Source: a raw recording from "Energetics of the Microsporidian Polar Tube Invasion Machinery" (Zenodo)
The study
Live spores of the microsporidian Anncaliia algerae are filmed in a polar tube firing (germination) assay, in media with 0, 0.5, 1, 2, 3 or 4% methylcellulose. Methylcellulose is a thickener that raises the viscosity of the medium; 0% is the control.

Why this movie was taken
It is one recording of many, spore 2 of the 2% condition, collected to compare spores across viscosities. It is a single panel with one greyscale transmitted-light channel (exact contrast method uncertain) and no fluorescent marker: brightness reflects refraction and focus. There are 199 frames, 7.59 ms apart (about 132 per second), from 0 to 1.50 s; 0.1524 µm per pixel, field 48.3 by 48.9 µm. Time 0 is only the clip start; the germination trigger, its timing and the temperature are unknown. The authors cropped the clip in space and time around one spore, and other spores and their tubes may be in view. All frames are kept, with light smoothing and a fixed nonlinear contrast curve that boosts faint detail. Objects out of focus or outside the crop cannot be followed.

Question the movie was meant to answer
What, if anything, do the spore and its polar tube do in medium with 2% methylcellulose, and with what timing?

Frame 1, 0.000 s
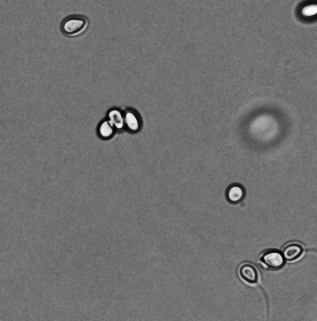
These are dormant spores of *Anncaliia algerae*, an obligate intracellular parasite that enters hosts by harpooning them. Each spore's chitin-rich wall encloses the infectious sporoplasm, a posterior vacuole and a long polar tube coiled around the contents and anchored at the anterior pole. From other work, germination is thought to raise internal osmotic pressure until the apex gives way; the tube then everts within a second or so, reaching many spore lengths, and the cargo travels through it. Thickening the medium with methylcellulose adds external drag, so the assay asks whether firing slows, shortens or fails when the tube must push against more resistance.

The population is already mixed. Two spores near the lower edge have fired before the clip began: each trails a thin tube from one pole, and their paler, ring-like interiors suggest that dense contents have been lost. Most of the others, including the outer two of the three-spore cluster and the lone round spore, remain strongly refractile with no visible tube, so they are probably still loaded. The cluster's middle spore has a darker centre, which could mean altered contents or merely tilt or focus. No tube is visibly emerging in the open medium yet, so which spore will fire cannot be told.

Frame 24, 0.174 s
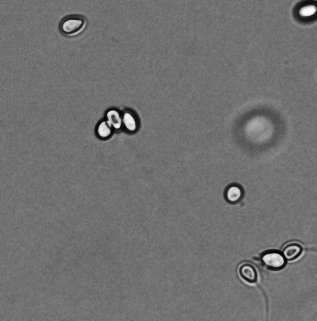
The loaded spore wedged between the two fired ones has probably begun to germinate. Its pole facing away from its fired neighbour changes little until about 0.12 s; a small dark tip then appears there at about 0.13 s and is unmistakable by 0.14 s. By 0.174 s this projection extends roughly 1 µm into the medium. This is most likely the first everted segment of the polar tube: internal pressure has probably breached the thin apex, and the tube is turning inside out at its tip. The small bright sliver lying against this pole from the start is a separate structure: the projection emerges beside it, and the sliver fades as the spore starts to turn. It is therefore more likely attached material than an early apical bulge.

The spore body remains bright and refractile, so most of its contents are probably still inside, consistent with the tube leading and the sporoplasm following. The other spores show no new tubes. The cluster and lone spores drift together slightly, while the lower group stays put, suggesting passive flow past spores attached to the surface.

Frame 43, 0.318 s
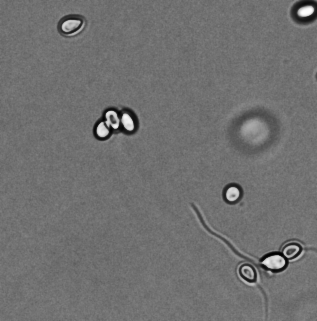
The spore is firing, which confirms that the projection was the first everted polar tube. Within 0.144 s the tube lengthens from 1–2 µm to about 14 µm. It speeds up as it goes, from a few tens of µm/s at first to well over 100 µm/s in the latest step. So 2% methylcellulose has not prevented firing here, though any slowing can only be judged against the other conditions.

Earlier bends largely persist while the front advances, fitting eversion, in which new tube is added at the tip. A shaft that stays put would limit sliding drag against the thick medium. The acceleration suggests that driving force is rising or internal resistance is falling; early out-of-plane growth could also hide length.

The spore body remains refractile, so bulk emptying is not yet evident, but its firing pole has become more tapered. The body also shifts slightly away from the tube, possibly as recoil. No other spore has fired.

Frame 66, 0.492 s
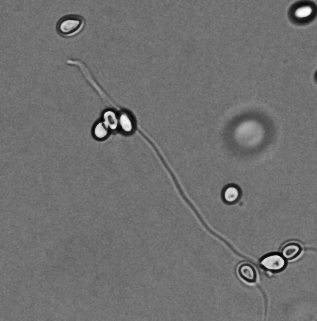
The tube has passed its fastest phase and is now slowing. The front covers about 7 µm between 0.318 and 0.349 s, roughly 240 µm/s, and is fastest, near 270 µm/s, just before it reaches the three-spore cluster at about 0.37 s. It averages about 190 µm/s while passing the cluster and falls to about 60 µm/s by 0.48–0.49 s. That peak sits near the 300 µm/s upper speed quoted for this species (PMC10468886). Projected length reaches about 43 µm, many spore lengths in roughly a third of a second. Most proximal bends stay in place throughout, further supporting eversion at the tip.

The slowdown could mean falling driving pressure, coiled tube running out, or growing resistance inside the tube. The distal stretch looks pale and defocused and its tip hooks sideways, so growth out of the focal plane may exaggerate it. The cluster moves only with the general drift, so the tube probably passes at another depth.

The spore interior has begun to change as the tube lengthens. A dark area appears from about 0.32 s in the half away from the tube and grows, and the bright interior dims, while the unfired lone spore keeps its brightness. The expanding posterior vacuole or space left by departing tube and contents could explain this; how much cargo has left cannot be told. No other spore has fired.

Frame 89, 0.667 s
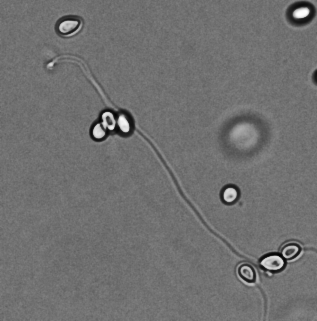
The tube's rapid run is ending, but its front kept advancing into this interval before its distal end began to curl. From about 0.51 s a blurred stretch grows beyond a sharp bend, and by about 0.61 s its end lies some 5 µm beyond the tip position at 0.492 s, at least 40 µm/s and far more than drift. Eversion was therefore slowing rather than finished, and was probably carrying the tip out of the focal plane. The blurred stretch then fades, so growth after about 0.61 s cannot be measured. The compact bright spot at the bend, which shifts outward, is most likely tube turning steeply through the focal plane, although cargo cannot be excluded.

The distal part also bows sideways into a broad arc, while the proximal shaft keeps its shape. The far end is therefore flexible and being displaced, perhaps by continued eversion pushing against the viscous medium.

The spore body remains refractile, but its dark area persists and enlarges to about a quarter of the bright interior. That suggests a lasting internal rearrangement, perhaps the posterior vacuole or space left by departing contents. No released sporoplasm is recognisable, and no other spore has fired.

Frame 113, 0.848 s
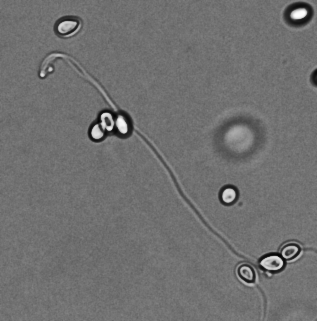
The tube is still changing at its far end, but it is now coiling rather than lengthening straight ahead. The bend turns into a tight curl by about 0.73 s, opens into a wider C by 0.76 s, and becomes a hook with two compact bright spots by 0.82–0.85 s. The hook brings roughly 3 µm more tube into view, some of which may have been out of focus before, so eversion has probably slowed but may not have stopped.

The stretch just beyond the three-spore cluster bows sideways by a few tenths of a micrometre, against the general drift, while the proximal shaft barely changes. This fits compression and buckling as late eversion pushes against the viscous medium, although relaxation of a curved tube could look similar. The two spots are most likely tube turning through the focal plane; emerging cargo is possible.

The firing spore remains refractile, but its dark area has grown slightly, to nearly 1 µm² or close to a third of the bright interior. A change this lasting fits a real internal rearrangement or gradual loss of contents better than a passing focus effect. No other spore has fired.

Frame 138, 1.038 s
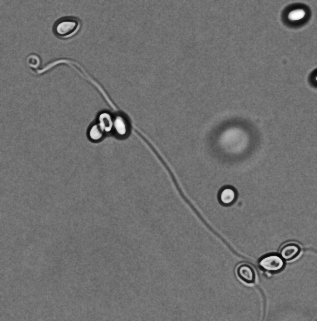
The tube's main run is over, but its far end is still being reshaped, and a small round structure has formed at the tip. The hook tightens until about 0.91 s. By 0.94 s a curl appears on the outer side of the bend, and by 1.04 s it looks like a nearly closed ring about 2 µm across. The stretch behind it flattens from a C into an S, while the proximal shaft holds still.

The ring's gradual closure from an open curl favours a loop of tube, made by slow late eversion or by a flexible tip twisting through the focal plane. If so, it brings several micrometres more tube into view. A first droplet of sporoplasm could look similar, since in other work the cargo emerges as a rounded body at the tip; growth or rounding of the ring would support that.

The firing spore remains refractile and its dark spot persists, so wholesale emptying is not evident. No other spore has fired.

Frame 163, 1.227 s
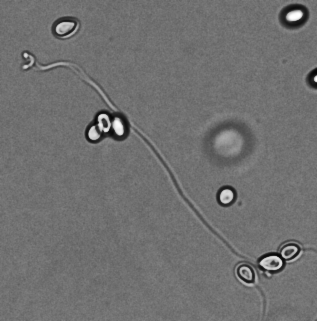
The far end of the tube is still reshaping, but it has almost stopped advancing: the outermost visible point moves only about 1 µm in 0.19 s, part of it drift. The ring at the tip stays closed until about 1.10 s, opens on its outer side by 1.14 s, and is a C about 2.5 µm tall with two bright ends by 1.23 s. A sporoplasm droplet should have grown or rounded up, so this opening favours a loop of tube. The shaft fades as it nears the convex side of the C, so where it joins cannot be resolved here; the tube probably curls in three dimensions, with the bright ends marking where it turns through the focal plane.

The S-bend behind the loop flattens slightly, while the proximal shaft keeps its shape. Slow residual eversion or elastic relaxation in the viscous medium could explain both changes; hidden out-of-focus length prevents a choice.

The firing spore remains refractile, unlike its paler fired neighbours, but its dark area now takes up over a third of the bright interior. Contents may be leaving gradually; cargo arrival at the tip is still not evident. No other spore has fired.

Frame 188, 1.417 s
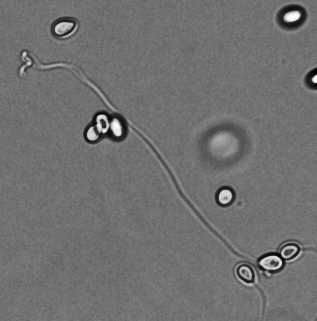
The far end of the tube is still unfolding, so slow eversion may continue more than a second after the projection first appeared, although the forward run has ended. From about 1.32 s the lower arm of the C lengthens into a tapered, outward-pointing strand, and the terminal structure grows from about 2.5 to 3.5 µm tall. That is only about 8 µm/s, against more than 200 µm/s at peak. Uncoiling, or tube tilting into focus, could give the same gain without new eversion.

The tube now appears to run up to the upper bright end, double back and leave along the lower arm, which further favours folded tube over a sporoplasm droplet.

The proximal shaft keeps its bends, so movement remains concentrated distally. The firing spore stays refractile while its dark area enlarges slightly, leaving cargo transfer undemonstrated, and no other spore has fired.

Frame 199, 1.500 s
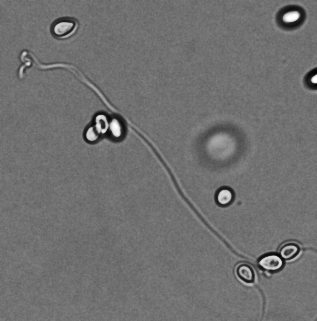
The tube is still unfolding slowly at its tip as the clip ends. Over these last 0.083 s the lower arm of the terminal fold extends by about 0.4 µm, roughly 5 µm/s, several times the general drift of about 1 µm/s and in a different direction. This is real movement, though continued eversion cannot be separated from slow unfolding or tilt. The bend between the two arms looks slightly more compact, which fits tube still shifting through the focal plane. The proximal shaft holds its shape back to the spore.

In 2% methylcellulose, then, this spore fired successfully: the tube emerged by about 0.13–0.14 s, peaked near 270 µm/s at about 0.34–0.37 s, and largely finished its forward run by about 0.6 s, leaving mainly distal reshaping. Whether the thick medium slowed or shortened it needs the other conditions.

The spore is still refractile but clearly darker inside than during the fast run, and no sporoplasm is recognisable at the tip. Cargo may still be in the tube, be hidden out of focus, or have failed to arrive. No other spore fired.

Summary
*Anncaliia algerae* spores store a long coiled polar tube that, when germination raises internal pressure, is thought to evert like a sleeve and carry the sporoplasm into a host. Two spores had fired before the clip. A loaded spore between them showed its first projection at about 0.13 s. Its tube reached about 14 µm by 0.318 s, peaked near 270 µm/s at about 0.34–0.37 s, and reached about 43 µm by 0.492 s, when its front had slowed to about 60 µm/s. The front went about 5 µm further, out of focus, by about 0.61 s. Bends in the proximal shaft held their positions while the front advanced, as expected if new tube is added at the tip.

After that, change was mostly distal: a hook at 0.848 s, an apparent ring at 1.04 s that reopened into a C by 1.227 s, then a folded end with an outward strand still extending at about 5 µm/s at 1.5 s. Visible tube finally measured roughly 50–55 µm. Slow eversion, uncoiling and tilt into focus could all contribute. Meanwhile a dark area inside the firing spore grew steadily. No sporoplasm was recognisable, and no other spore fired.

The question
The movie answers the question partly. It clearly shows that a spore can fire a long tube in 2% methylcellulose: loaded at 0.000 s, firing at 0.318 s, tube extended at 0.848 s. First projection to the end of the forward run took about 0.4–0.5 s, followed by nearly a second of distal reshaping (0.848, 1.227 and 1.500 s). Final length, exact stopping time and late speed are uncertain because the distal tube leaves focus. The peak is close to the upper speed quoted for this species, 300 µm/s (PMC10468886), and one 0% control clip of the same dataset peaks at a similar 250–270 µm/s, so no gross slowing is apparent; single spores cannot exclude a smaller effect of viscosity. Cargo delivery is not shown, and the delay from trigger to firing is unknown.

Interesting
1. The firing spore darkened inside, starting during the fast run: a dark area appeared in the half away from the tube at about 0.32 s and grew to about two fifths of the bright interior by 1.5 s, while the unfired lone spore did not change. Posterior-vacuole expansion or gradual loss of contents could explain it. Lasting refractility does not prove that the cargo stayed inside: another 2% spore stayed bright after a rounded body, probably sporoplasm, appeared at its tube tip. I am confident of the darkening, not of its cause; tilt and focus also affect brightness. Labelled nuclei or cytoplasm would test it.

2. No rounded body appeared at this tip within about 1.4 s of emergence, whereas two other 2% clips show one about 0.9–1.1 s after emergence. Cargo here may be slow, stalled or hidden out of focus. Confidence is low. Longer recordings at several focal depths would separate these.

3. The distal tube curled and unfolded while the proximal shaft held its course. Late eversion may buckle a flexible end against the thick medium, or the end may relax elastically. I am confident of the contrast, not the cause. Fast volumetric imaging of labelled tubes across viscosities would separate growth from bending.

4. The bright sliver beside the firing pole at 0.000 s fades as the spore turns, and a speck is seen on the spore's flank from about 0.26 s. It is therefore more likely attached material than an apical bulge. Confidence is moderate. Wall staining and correlative electron microscopy could identify it.

